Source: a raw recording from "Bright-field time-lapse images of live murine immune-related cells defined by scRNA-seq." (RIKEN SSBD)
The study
Single live mouse cells were filmed in bright field, then isolated by an automated cell picker and profiled by single-cell RNA sequencing, which gave each cell its type. One set covers three cell lines (T cell, leukemia, hematopoietic progenitor); the other covers primary CD4+ T, CD8+ T and B cells from blood.

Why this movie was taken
It is one of many recordings in a collection linking images of live cells to sequencing-defined types, and was not chosen for any event. It shows one cell typed as T cell line; the lines were imaged as a mixture (inferred from the file name). Single panel, greyscale transmitted light, one focal plane, Nikon Ti2-E, 20x objective. There is no reporter; brightness is optical contrast and depends on focus. 30 frames, 1 min apart, 0 to 29 min. The field is a 32 x 32 µm crop, apparently re-centred on the cell in each frame, so travel across the dish cannot be read. Frames were enlarged 4x (0.08 µm per pixel as shown; original 0.32 µm), with fixed contrast and no averaging. No treatment or control is recorded; medium, temperature and substrate are unknown.

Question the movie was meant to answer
What do the outline, surface and internal contrast of this cell look like over 29 min, and do they change?

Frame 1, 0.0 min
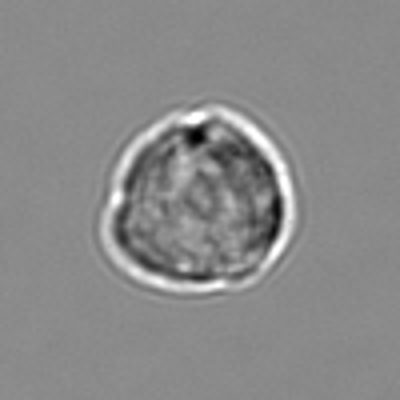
A single T-lineage cell, identified by its later sequencing, is living in suspension or only loosely attached. In such lymphoid lines a large nucleus fills most of the cell, leaving a thin rim of cytoplasm with mitochondria, vesicles and lipid droplets. Beneath the membrane, a cortex of actin and myosin pulls the cell toward a sphere. Where that cortex tightens, or detaches from the membrane, the surface dents, bulges or blebs; where actin polymerises, it pushes out protrusions, and T cells can polarise this way and crawl. With no stimulus recorded, the film probes how much the cell reshapes itself unprompted over half an hour.

The cell now looks intact and rounded but not relaxed into a perfect sphere: it is about 14 µm across, far larger than a typical resting blood T cell and plausible for a growing line. Its edge is continuous, with a shallow dent on one flank, a blunt corner and another slight indentation, suggesting uneven cortical tension or low bulges. No extended lamella or uropod shows polarity. The interior is finely mottled, without a clear nuclear boundary. A compact dark body about 1.5 µm wide sits just inside the edge beside the blunt corner, perhaps a droplet, vesicle or membrane fold; contrast alone cannot tell.

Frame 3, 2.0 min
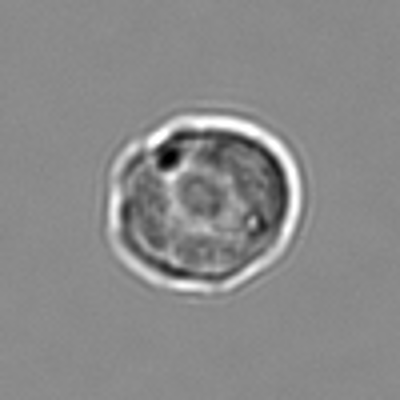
The cell is actively remodelling its cortex: within a minute its outline changes from blunt-cornered to polygonal, and by 2 min one side has rounded into a broad, smooth arc while a sharper notch remains on the neighbouring flank. Bulges and dents redistributing this fast, with little change in overall size, suggest local shifts in actomyosin tension or membrane attachment, probably pushing cytoplasm from one region to another. The cell extends no sustained leading edge.

The dark body persists and shifts about 3 µm around the periphery, ending beneath a dent. It may be carried by the cortex or by rotation of the whole cell, and a membrane fold remains possible. A rounded central structure about 3.5 µm wide, already faint at 1 min, is now clearer within a paler zone, plausibly a nucleolus inside the nucleus. A small refractile granule also appears near the opposite periphery. A slight focus change could reveal both.

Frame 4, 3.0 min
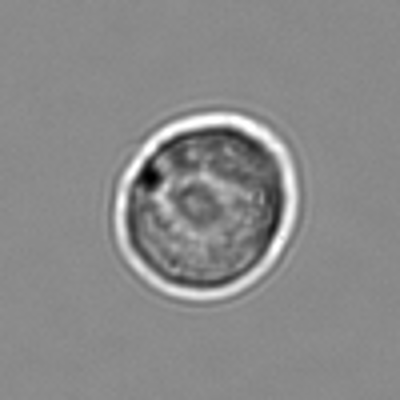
The cell smooths its edge: within a minute the notch and angular corners disappear, leaving a nearly smooth oval with only a slight flattening on one flank. Its overall size is about the same, so it probably drew in low bulges and redistributed cytoplasm as cortical tension became more even, rather than swelling. Reattachment of membrane to cortex could do the same, and the reversal looks more like shallow, transient bulging than commitment to a polarised, crawling shape.

The dark body outlasts the dent and now sits against a smooth edge, about 2 µm further around, so it is more likely a droplet, vesicle or adherent particle than the membrane fold considered earlier. It and the faint refractile spot opposite, if that is the same granule, turn in the same sense by 25-30°. The rest of the mottled interior turns by roughly 40° the same way, and so does the long axis of the oval, so the whole cell probably rotates rather than only its outer layer. The presumed nucleolus stays central. Sharper cytoplasmic mottling may reflect organelle movement or a different optical section.

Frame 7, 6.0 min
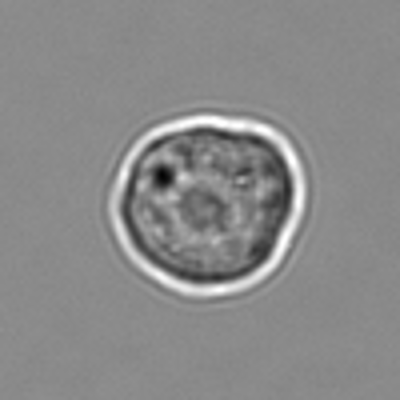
The cortex has not settled: the smooth oval at 3 min was a brief state, and the cell is bulging and denting again with little change in overall size. One flank flattens by 4 min, and at 5 min a blunt corner projects about 1 µm from it. There the bright rim breaks over some 1.5 µm and darker material reaches the gap, perhaps a tiny bleb or protrusion through a locally weak cortex. By 6 min the rim is whole again and the corner has softened, while a shallow dent and a flattened side appear elsewhere. A site of weak or strong cortical tension that wanders around the cell would explain this, and no bulge becomes a stable front.

The dark body, now clearly separated from the edge, is more likely an internal droplet or vesicle, although a particle above or below the cell would look similar in projection. Between 5 and 6 min the bright granule, if it is the same one, shifts about 2 µm and dims while the dark body moves less than 1 µm. This weakens the earlier idea of whole-cell rotation and suggests partly independent movement, through cytoplasmic flow or transport. The presumed nucleolus stays central.

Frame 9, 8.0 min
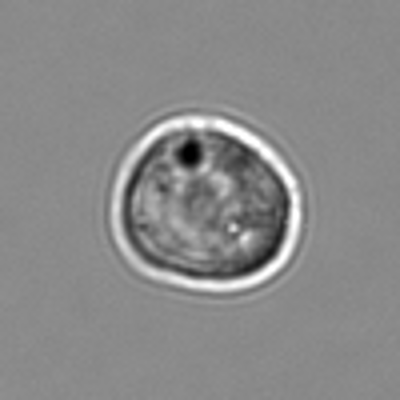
The cell's interior has turned in a burst, opposite in sense to the turn at 3 min, while its cortex keeps reshaping. Between 6 and 7 min the dark body moves nearly 3 µm around the periphery, about 37°, and the mottled interior, including the nuclear region, turns by the same amount. The bright granule, if the same one, travels a similar distance in the same sense but swings about 50°; by 8 min it adds another 20° against 5° for the dark body. Rotation therefore regains support after the previous note, although the granule's extra swing does not fit a rigid spin. Flow of cytoplasm driven by uneven cortical contraction, or tilting of the cell, could explain the difference.

By 7 min the cortex has flattened one flank and produced a blunt corner beside it. By 8 min the flank remains straight, the corner is broader and a shallow dent has formed on the opposite side, still without a sustained front. The presumed nucleolus stays near the centre but becomes less distinct, and a second bright patch appears beside the granule. Reorientation or a focus change could cause both, as well as the dark body's larger, darker appearance, which need not mean growth.

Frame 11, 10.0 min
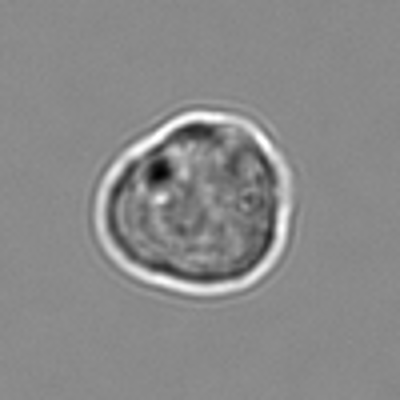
The cell keeps remodelling its cortex, and its contents swing back, reversing the turn of 7 min. Between 8 and 9 min the straight flank breaks into a bulge with a small notch beside it, and the opposite side becomes angular; by 10 min the bulge has broadened and the neighbouring flank beside the dark body has sunk inward. Overall size changes little, so cytoplasm is probably being squeezed from contracting regions into softer ones. Bulge and dent on adjoining flanks still fall short of a sustained front.

Around the cell's centre, the dark body and bright granule both turn by about 20° in the same sense by 9 min, and by roughly 15-20° more by 10 min if a small ringed spot is the granule out of focus. This fits whole-cell rotation, though the rest of the mottling follows only weakly, so internal flow is not excluded. Tilt could also explain the changed granule, the blurring of the presumed nucleolus, clearer at 9 min, and a new bright spot about 2 µm from the dark body, perhaps another vesicle or droplet entering focus.

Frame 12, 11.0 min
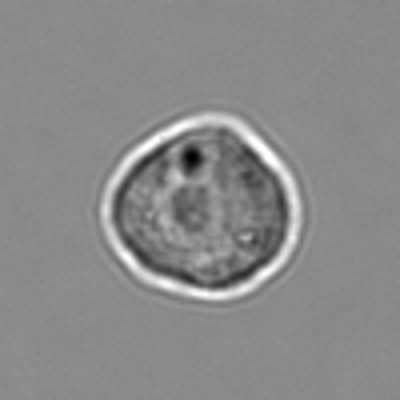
The cell's contents reverse again and now turn together. Around the cell's centre, the dark body and the ringed spot on the opposite side both swing by roughly 35-40°, against the sense of the previous two minutes, each moving about 2.5 µm. The central region around the presumed nucleolus turns by about the same angle, so the nucleus probably turns with them. The spot is now bright inside a dark rim, which supports the earlier guess that it was the granule out of focus. The matched angles favour rotation of the cell's contents as a body, though bulk circulation of the cytoplasm could look similar.

The dents and corners do not turn with them: the hollow beside the dark body fills out, the neighbouring flank straightens, and a blunt corner forms at the far side of the cell. Cortical tension is therefore probably still being redistributed while the contents turn, with little change in overall size and no sustained front.

The presumed nucleolus is distinct again, about 3-4 µm across within a paler zone, while the bright spot beside the dark body has faded to at most a faint patch. Slight tilt or refocusing could cause both changes.

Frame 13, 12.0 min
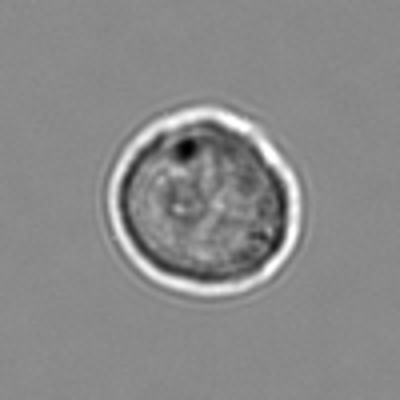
The cell relaxes toward a sphere around most of its edge and turns far less than in the previous minute. The corners at the far side and along the adjoining flank smooth into a broad arc, probably as cortical tension evens out there. The edge near the dark body stays irregular, with a low, blunt bulge beside a flattened, slightly dented flank. The dark cortical band breaks beside this bulge and paler material lies beneath it, so the membrane may be locally lifted from the cortex, although tilt could look similar. Overall size changes little.

Around the cell's centre, the dark body and the probable granule shift by only about 10° in the same sense, so any whole-cell rotation is intermittent. The granule also lies about 1 µm nearer the edge and now looks like a bright spot beside a dark streak, which suggests additional tilt or independent movement. The presumed nucleolus is broken up by bright spots and less distinct, more likely a different optical section than a structural change.

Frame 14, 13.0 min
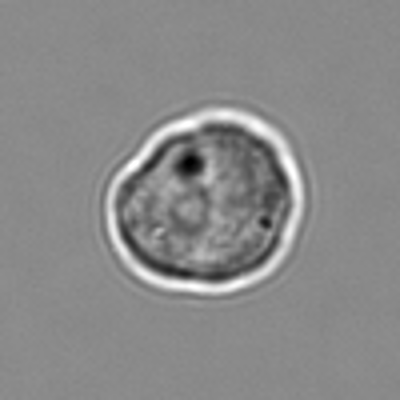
The cell's brief relaxation reverses as cortical tension shifts to the other side of the low bulge. The flank that was dented at 12 min rounds outward, while the previously smooth flank beside the dark body sinks inward by roughly 1 µm, leaving blunt shoulders at either end. Overall size changes little, so local actomyosin contraction is probably displacing cytoplasm into neighbouring, softer regions. A break in the dark cortical band persists at the small notch where the sunken flank meets the bulge, again possibly local membrane lifting or tilt.

The dark body moves about 1.3 µm toward the centre with almost no turning, keeping a similar gap from the edge, as though pushed inward with the flank. This fits an internal droplet or vesicle and shows that coherent rotation has paused. Near the opposite edge, a compact dark spot may be the granule at another focal level, shifted about 1 µm. The presumed nucleolus is again a distinct rounded structure, so its speckled look at 12 min was probably optical.

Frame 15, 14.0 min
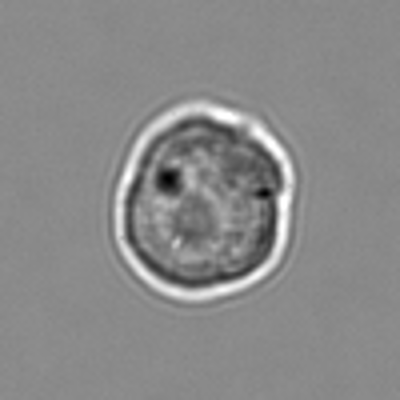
The cell turns again as a whole after the pause at 13 min, now against the sense of the large turn at 11 min. Around the cell's centre, the dark body swings by about 35°, while the dark spot across the cell (the probable granule) and a small bright granule near the presumed nucleolus each turn by about 25° in the same sense, moving roughly 2 µm. The rest of the mottled interior, including the nuclear region, turns by about 30°. Agreement this broad favours whole-cell turning, although unequal landmark angles leave room for some tilt or internal flow.

The outline partly turns too: the oval's long axis swings the same way by somewhat more than the contents, so the cell's new direction of elongation is at least partly carried round. The cortex also reshapes locally. The sunken flank beside the dark body fills out, probably as tension there eases, with little change in overall size. On the far side, a low bulge is now bounded by two notches where the dark cortical band breaks; the dark spot lies at one. The upper notch is displaced against the rotation, so it is probably newly formed. Weak membrane-cortex attachment could produce a shallow bleb here, but tilt could look similar. The presumed nucleolus stays central and is less distinct, probably for optical reasons.

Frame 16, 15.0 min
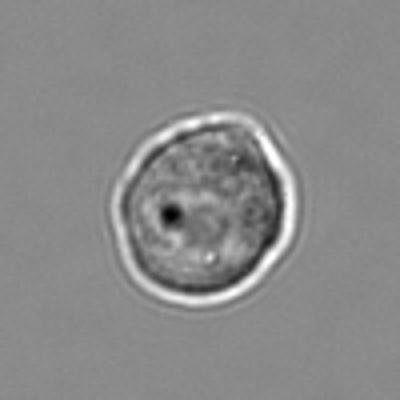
The cell's contents make their most coherent turn so far, strengthening the case for whole-cell rotation. Around the cell's centre, the dark body and the small bright granule near the presumed nucleolus each swing by about 40° in the same sense, moving nearly 3 µm. On the far side, a dark patch beside a bright spot lies where a similar turn would carry the probable granule, although its changed appearance makes that match tentative. The slightly off-centre presumed nucleolus shifts the same way, so the nucleus probably turns too. Bulk cytoplasmic circulation remains possible.

The cortex reshapes again with little change in overall size. The double-notched bulge is replaced by a blunt corner with a weak dark band, beside a straightened flank and a new shallow dent. Local contraction probably pushes cytoplasm into a softer corner, but one notch could also have been carried there by rotation. The dark body looks smaller and rounder, most likely through focus.

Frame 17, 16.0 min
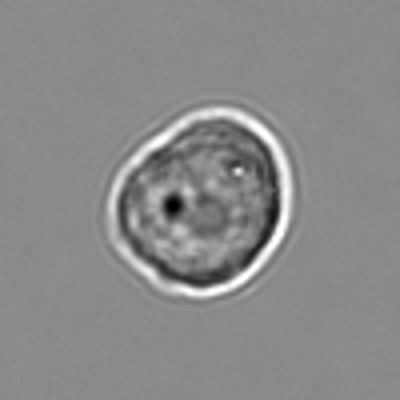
The cell's turning pauses again while its cortex reverses. The dark body and presumed nucleolus shift together by only about 0.7 µm and keep their relative positions, so that part of the interior barely rotates. The bright spot with a partial dark rim now resembles the granule seen at 11 min, which supports the tentative match at 15 min. It ends about 1.6 µm nearer the level of the dark body, so it probably moved independently, although tilt could contribute. The small granule near the presumed nucleolus is lost from view, probably out of focus.

The blunt corner and neighbouring dent smooth into a broad arc with a restored dark band, consistent with recovered cortical support there. Meanwhile, the flank between this arc and the dark body sinks inward, and a small notch forms on the cell's other side. A dark curved line lies about 2 µm beneath the rounded end. It might be the nuclear margin or cortex left behind by a bulge; one optical section cannot decide. Overall size barely changes.

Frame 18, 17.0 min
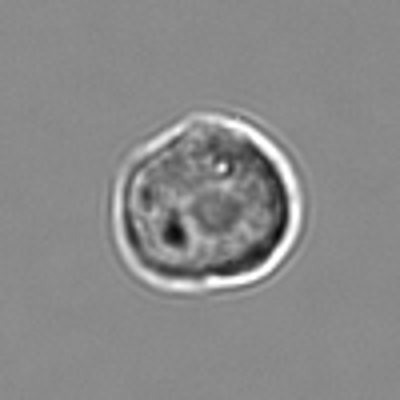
The cell turns again after the pause, and this time a surface feature may move with it. The line joining the dark body and ringed granule swings by about 25°, while their separation stays near 6 µm, supporting whole-cell rotation without relying on the cell's estimated centre. The small notch shifts around the edge in the same sense by about 20°, so some of its displacement may be carried by the turn. The dark body also sits farther out and the granule nearer the centre, suggesting tilt or internal flow as well.

The cortex still reshapes: the rounded end becomes a blunt corner beside a straightened flank, with little change in overall size. The restored dark band there is lost again and pale, granular material lies beneath, perhaps a shallow bleb as cortical support weakens, or tilt. The curved line is gone, leaving its identity unresolved. The presumed nucleolus is clearer, the dark body is pear-shaped and another dark spot lies near the edge, probably revealed by a changed optical section.

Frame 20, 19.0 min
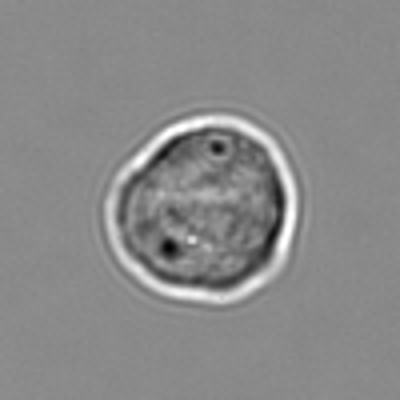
The cell's contents keep turning for another minute and then swing back. By 18 min the dark body moves about 1 µm, some 20° further in the sense of the turn at 17 min, and the mottled interior follows by 10-20°. By 19 min the dark body moves about 1.5 µm and both reverse by about 13°, so there is little net turn. The dark body's bright neighbour does not follow: it swings from one side of it toward the cell's centre, so the two are not held rigidly together. The ringed granule blurs to a dark patch and a compact dark spot lies near the edge at 19 min. If these are the granule defocused, as suspected at 13 min, it turns out and back with the dark body, but their separation grows from about 6 to 9 µm. Loss of the presumed nucleolus from view also favours added tilt, though internal flow may contribute.

The cortex supports the rounded end again: its blunt corner becomes an arc with a restored dark band by 18 min, so the pale patch was transient, bleb or not. A notch on the adjoining flank softens by 19 min, while a two-cornered dent on the opposite side becomes one blunt corner. The outline is slightly larger, perhaps through flattening or focus, but no front forms.

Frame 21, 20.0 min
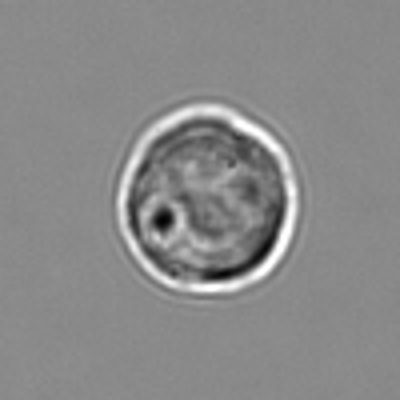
The cell rounds up again as its cortical tension evens out. The notch on one flank and the blunt corner opposite both smooth away, leaving a nearly circular outline interrupted by one new shallow dent and a flattened flank. The outline loses its slight enlargement from 19 min, more likely through rounding or focus than a real volume change. The dent is too far from the old notch for the turn below to have carried it, so it probably formed by local contraction.

The contents continue the backward turn begun at 19 min: the dark body swings by about 25° at a nearly unchanged distance from the cell's centre, and the region around the presumed nucleolus turns by about 30°. A diffuse dark patch lies near where a similar turn would carry the spot across the cell, but that match is tentative, and the bright neighbour is no longer distinct. The presumed nucleolus returns and the dark body gains a bright ring, fitting tilt or refocusing. A curved line again lies about 1.5 µm beneath one rounded end, as at 16 min, perhaps the nuclear margin or residual cortex.

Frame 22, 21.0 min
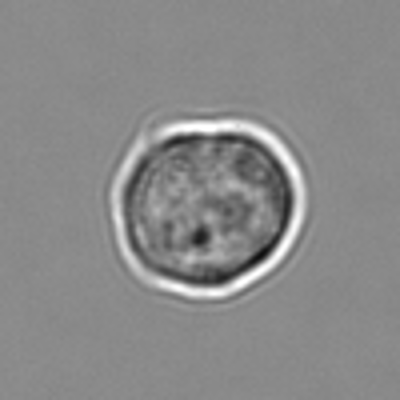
The cell's contents reverse and turn forward again, undoing the turn of 20 min, and its cortex abandons the near-circle. The dark body moves about 3 µm, swinging around the cell's centre and drawing inward. The line from it to the presumed nucleolus turns by roughly 30°, but their separation shrinks from about 4 to 3 µm. Whole-cell rotation combined with tilt fits best, especially as the dark body is fainter and has lost its bright ring, though internal flow could contribute. The dark patch across the cell fits a similar turn, but could instead be the patch previously beneath the dent.

Meanwhile the dent fills out, the neighbouring end flattens and the cell widens crosswise with little change in overall size, probably as contraction redistributes cytoplasm. At the corner beside that end, the dark cortical band breaks and the boundary blurs outward slightly, perhaps a shallow bleb or tilt; no front forms. A faint curved line now lies beneath an adjoining flank, roughly where the turn would carry the earlier one, tentatively favouring an internal boundary such as the nuclear margin.

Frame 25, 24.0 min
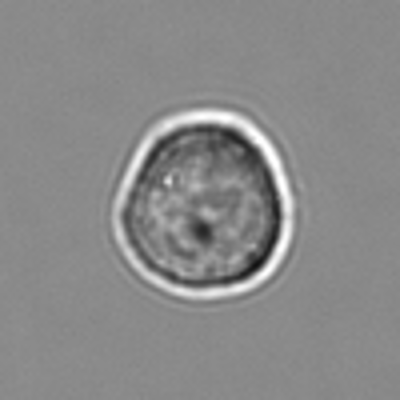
The cell makes one short, coherent turn while a broad bulge forms and is resolved beside it. Between 22 and 23 min, the lines from the dark body to the presumed nucleolus and to a small ringed bright spot both swing by about 25° in the same sense; turning is slight before and after. This supports intermittent whole-cell rotation that includes the nucleus, although tilt probably alters the landmarks' contrast. The ringed spot, 5-6 µm from the dark body, may be a better match for the earlier granule than the dark patch favoured at 21 min.

The cortex becomes polygonal by 22 min. By 23 min one flank bulges between a dent and a sharp notch, with its dark band weakened and a curved line beneath. Here, unlike the line at 21 min, residual cortex under a shallow bleb is plausible. By 24 min the notch has smoothed and the band is restored, suggesting cortical recovery. The rounded-triangular cell keeps a similar size and forms no sustained front.

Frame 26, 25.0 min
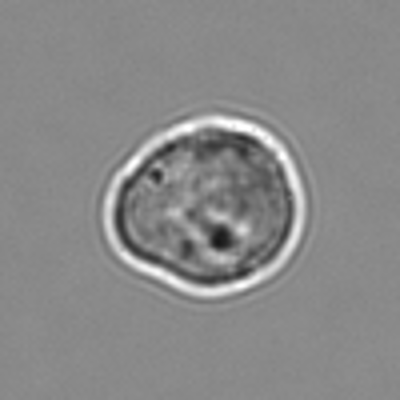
The cell drops its rounded-triangular shape and pushes cytoplasm sideways, probably because its cortex contracts on two flanks at once. One flank sinks into a shallow dent near the dark body while the flank opposite straightens, leaving a broad, blunt lobe between them. The cell widens by about 1.5-2 µm and shortens by less than 1 µm. The lobe keeps a strong dark band and smooth edge, so it looks more like squeezed cytoplasm than a detached bleb or crawling front. The band weakens elsewhere, between the straightened flank and its neighbour, perhaps through tilt or reduced cortical support.

The contents do not turn rigidly this time. The dark body moves about 1.5 µm, whereas the probable granule moves about 1 µm outward toward the straightened flank. Their separation grows from about 5 to 7 µm, more than the cell's widening explains, so tilt or internal flow contributes. The granule's bright spot is replaced by a dark one with a pale surround, which supports the 13 and 19 min suspicion that defocus turns it dark.

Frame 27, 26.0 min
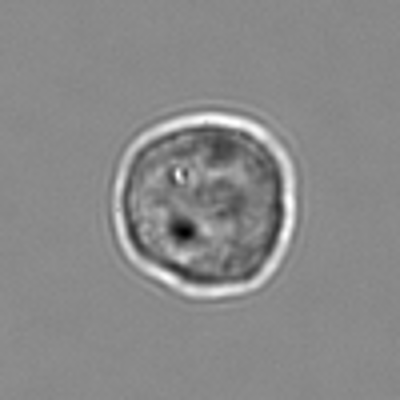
The cell draws its broad lobe back in within a minute and returns almost to a circle, probably as contraction on the two flanks eases and cortical tension evens out. The straightened flank bows outward, while the dent near the dark body softens to a flat stretch between blunt corners. The cell narrows by about 1.5 µm and barely lengthens, so its outline is slightly smaller, more likely through a change in height or tilt than volume loss. So quick a retraction supports squeezed cytoplasm rather than a crawling front.

Its contents turn, against the sense of the turn at 23 min, but not rigidly. The line from the dark body to the probable granule swings by about 40°, yet their separation falls from 7 to 4.5 µm. The dark body moves about 3 µm around the centre, while the granule moves about 2 µm, mostly inward, and brightens again within a partial dark rim. Rotation with tilt fits best, though flow as the lobe empties could contribute. A rounded structure near the centre, perhaps the nucleolus, becomes clearer.

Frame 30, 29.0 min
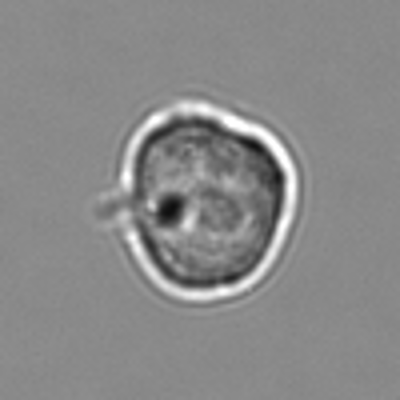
The cell ends the recording by sending out its longest projection so far: within the last minute a narrow, blurred extension about 3 µm long appears on the flank beside the dark body. The bright rim and dark cortical band are interrupted at its base, as the rim was at the much smaller corner of 5 min, so membrane may be bulging through a local cortical weakness as a narrow bleb, or actin may be pushing it out. A particle or shed membrane stuck to the surface would look similar, and a single frame cannot show whether the projection lasts or marks polarity.

The cortex was already contracting in quick local bursts. A sharp notch cuts the opposite flank at 27 min, then softens as a deeper dent forms near the dark body at 28 min, where the rim at the old notch fades. Both smooth by 29 min, leaving a shallow dent elsewhere and little change in overall size. The projection lies too far from the deeper dent for the modest turn to have carried it there.

The dark body moves about 2 µm, mostly after 27 min, continuing the sense of the turn at 26 min. The probable granule does not follow at 28 min, but in the last minute a faint ring, tentatively the granule, and the mottled interior fit a turn of about 15°. The presumed nucleolus is distinct again, and the dark body looks larger, probably through focus.

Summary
A T-line cell's shape reflects its actin-myosin cortex, which squeezes cytoplasm wherever tension is uneven and rounds the cell when tension is even. This cell, about 14 µm across, reshaped throughout. It was dented and blunt-cornered at 0 min, a smooth oval at 3 min, asymmetrically bulged at 10 min, nearly circular at 20 min, rounded-triangular at 24 min, and pushed out a broad lobe at 25 min that was drawn back by 26 min. Most dents and corners lasted a minute or two and moved between flanks, while projected area stayed within about 6% of its mean, probably because contraction or membrane attachment shifted locally. No sustained front formed.

Its contents turned in bursts of about 20-45° a minute, most coherently at 3, 7, 14-15 and 23 min, with pauses around 12-13, 16 and 22 min, and the sense of turning reversed repeatedly. Whole-cell rotation with tilt fits best: the nuclear region turned with the dark body in several bursts, and the oval outline turned too at 3 and 14 min. Elsewhere the outline did not follow, and internal flow may contribute. A dark body persisted throughout, and the presumed nucleolus came and went, probably with focus. A narrow projection appeared at 29 min.

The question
Partly answered. The outline clearly changes, minute by minute, between near-round or oval (3, 20, 26 min) and dented, angular or lobed (0, 10, 24, 25 min). The surface stays mostly smooth, with passing notches, weakened stretches of its dark band (14, 17, 23 min) and brief breaks in its bright rim (5, 21 min), until the projection at 29 min. The interior stays mottled around one lasting dark body, traceable in every frame.

Internal contrast also changes, but a single focal plane cannot separate organelle movement from tilt or refocusing. Nuclear boundary, organelle identity, volume and migration remain unresolved. Three other T-line cells in the collection also reshape from minute to minute and stay compact, whereas one leukemia-line cell extends long lobes and a narrow tail through most of its recording. That suggests compact, restless rounding is common in this line, but so few cells cannot establish it.

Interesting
1. The cell rocks rather than spins. The dark body turns one way up to 3 min, back at 7, forward at 9-10, back at 11, forward at 14-18, back at 19-20, forward at 21-23 and back at 26-29 min. Turns from 11 to 15 min total over 100°, yet its net shift between 10 and 15 min is only about 50°, and it lies in nearly the same direction at 15 and 29 min. Cortical forces against a loose attachment, or fluid drift, could do this. Confidence: high that the turning reverses, low on cause. Test: compare neighbouring dead cells or beads, and inhibit myosin, while imaging in 3D.

2. The dark body outlasts every shape change and has a bright ring at 20 min, so it is probably a droplet or vesicle; an adherent particle remains possible. Confidence: high that it persists, low on identity. Test: focal stacks with lipid and lysosome dyes.

3. The 29 min projection, about 3 µm long, lies directly outward from the dark body, perhaps by chance. It could be a bleb, an actin protrusion, an early uropod or debris. Primary T cells do bleb when their actin cortex is weakened (PMC7028084), and another T-line cell here also shows brief ragged patches at its edge. Confidence: low. Test: film longer and faster with membrane and actin markers.

